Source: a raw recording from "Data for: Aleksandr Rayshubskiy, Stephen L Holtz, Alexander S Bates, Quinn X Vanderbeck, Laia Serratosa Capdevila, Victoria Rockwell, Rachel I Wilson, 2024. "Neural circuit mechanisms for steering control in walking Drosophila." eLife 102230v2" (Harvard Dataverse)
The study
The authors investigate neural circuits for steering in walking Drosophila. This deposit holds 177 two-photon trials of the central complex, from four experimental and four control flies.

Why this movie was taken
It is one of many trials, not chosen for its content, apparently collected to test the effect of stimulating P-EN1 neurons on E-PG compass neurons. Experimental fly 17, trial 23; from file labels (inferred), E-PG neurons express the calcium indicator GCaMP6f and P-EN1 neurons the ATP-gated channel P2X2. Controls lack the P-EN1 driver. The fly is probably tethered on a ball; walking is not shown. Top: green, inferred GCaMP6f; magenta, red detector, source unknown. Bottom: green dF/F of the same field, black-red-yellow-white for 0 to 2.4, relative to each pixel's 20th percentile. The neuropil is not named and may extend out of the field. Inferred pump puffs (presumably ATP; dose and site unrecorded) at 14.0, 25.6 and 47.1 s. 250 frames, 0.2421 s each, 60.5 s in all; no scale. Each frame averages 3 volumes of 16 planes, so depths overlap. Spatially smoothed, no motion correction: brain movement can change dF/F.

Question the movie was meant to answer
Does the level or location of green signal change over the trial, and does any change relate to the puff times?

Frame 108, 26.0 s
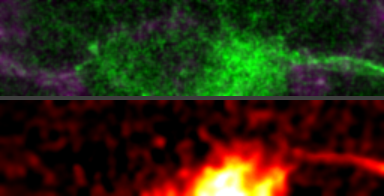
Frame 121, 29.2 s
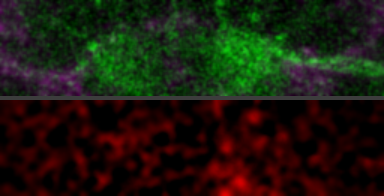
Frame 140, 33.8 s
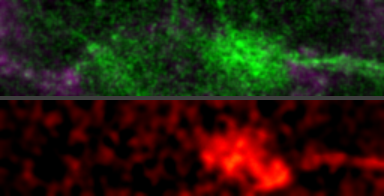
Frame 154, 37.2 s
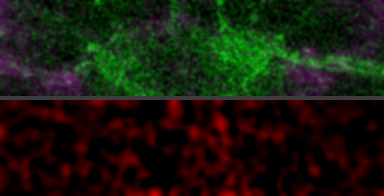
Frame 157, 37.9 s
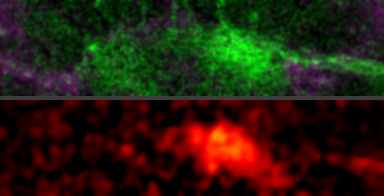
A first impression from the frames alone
A second E-PG bump appears about 8 s after every puff, following a quiet spell. Seen: each puff response dies away, the flank goes quiet, a weak patch returns at the cropped edge, and activity then occupies the flank. This happens at about 21.6-22.1 s, 32.3-33.8 s and 53.0-54.9 s, so all three flank bumps are established roughly 7.5-8 s after puffs at 14.0, 25.6 and 47.1 s. The first is weak and the other two are strong. The notes treat these bumps as spontaneous because they come too late for direct drive, but the similar delay was not considered. Inference: a slow after-effect could set it, such as recovery from adaptation or inhibition, clearance of ATP or its breakdown products, or a pause in walking followed by restart. Spontaneous bumps are frequent, so three matches could be chance.

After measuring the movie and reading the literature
Fly compass bump reappears; 8-second delay not repeated
After each of three chemical puffs in one recording, one flank of a fly's compass ring lit up, dimmed and lit up again about 8 seconds later, but none of 11 puffs in three other recordings showed a rise of that size at that delay, so this is most likely one compass bump moving about after a jump, as the source paper describes.

What fails first: the 8 s delay, seen after 3 of 3 puffs in this movie, was not found in the other three puffed experimental movies opened. None of 11 usable puffs gave a comparable rise in the answering flank, and the average was no larger than at random times (p=0.41). Scanning other delays found no shared one. The tests that would decide the cause, ball speed on the same clock and the remaining trials of fly 17, could not be run.

The fly's compass neurons carry one bump of activity around a ring. In this trial each puff throws it to the lower right. The flank then lights at 7.8, 8.05 and 7.6 s (half-rise), weakly after puff 1 and strongly after the others. It is not the second activity there: in all three cases the flank was already active 2-5 s after the puff. The patch at the cropped edge leads clearly in only one of three.

Could the recording have made it? Each frame averages three volumes and overlaps depths, and the lower ring is cropped. A bump that seems to fade may therefore have moved below the field, and the apparent quiet spell is partly a crop effect. Movement of the image is too small and brief to produce the late bumps; frames are not duplicated and little is saturated. My angles assume an ellipse fitted by eye.

Best reading, about 65%: a single bump jumps, wanders and brightens or dims with behaviour, and three delays agree by chance. The source paper reports the jump to a habitual site, return in 40% of trials, variable latency, and exclusion of trials with fading. Here a return to the earlier angle is seen in one of three puffs; one does not return and one cannot be judged.

Evidence against me: within this movie the alignment has p about 0.005-0.011, and all three puffs show the same order of angles, out to the flank, back toward the puff site, then the flank again, which is not a noise bias. Displacement at two of three onsets hints that the fly started moving, but the first shows none and the link over all onsets is weak. A walking pause of similar length in this trial is thus a live rival (18%); a slow after-effect is less likely (10%). My measure is also less sensitive in movies with large puff responses.

Claim kept: in one trial of one fly, three late bumps share a delay that did not recur in 11 other puffs; cause untested.

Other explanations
Puff followed by a stop and restart of similar latency in this trial, about 18%. For: stereotyped order in 3 of 3, displacement at 2 of 3 onsets, E-PG amplitude grows with turning speed (PMC5440168). Against: no displacement at the first; 0 of 11 elsewhere; ball data needed and not available.
Slow chemical or synaptic after-effect (adaptation, inhibition, ATP clearance), about 10%. For: three delays within 0.5 s. Against: 0 of 11 elsewhere; flank already active at 2-5 s in 3 of 3, not expected from a single slow recovery. Test needed: many puffs of fly 17, not available here.
Movement, projection or display artefact as the whole cause, about 2%. For: displacement up to 1.2 px at two onsets. Against: it lasts 1-3 frames, bumps last 1-2 s and appear in raw green and in the right tract. 
Remainder, about 5%: a mixture or something not considered.

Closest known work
Nearest: PMC12279373 (opened, source paper). Same: puff, jump, later return, variable latency, fading. Different: faded or non-returning trials were excluded; no 8 s event in the passages read. Left as new: only an unreplicated timing coincidence in one trial.
PMC5440168 (opened, passages): E-PG bump amplitude rises with turning speed; no puff-delay result seen.
PMC10881397 (opened, passages): P2X2/ATP in PFL2 cells alters turning and speed; different cells.
Green et al. 2019, cited by the source paper for this stimulation: not found in the searches, not opened.

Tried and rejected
Pooled rise at 7.3-8.2 s in three other movies: no excess. Delay scanned 3-10.5 s: no shared delay. Motion as the cause of the signal: too small and brief. Motion as a sign of the fly moving: only 2 of 3 late events, weak over all onsets. Angle bias from rectifying noise: not found. Duplicated frames and saturation: none of note. Two trial 18 delays (10.3, 8.9 s) dropped as the next puff's direct response.

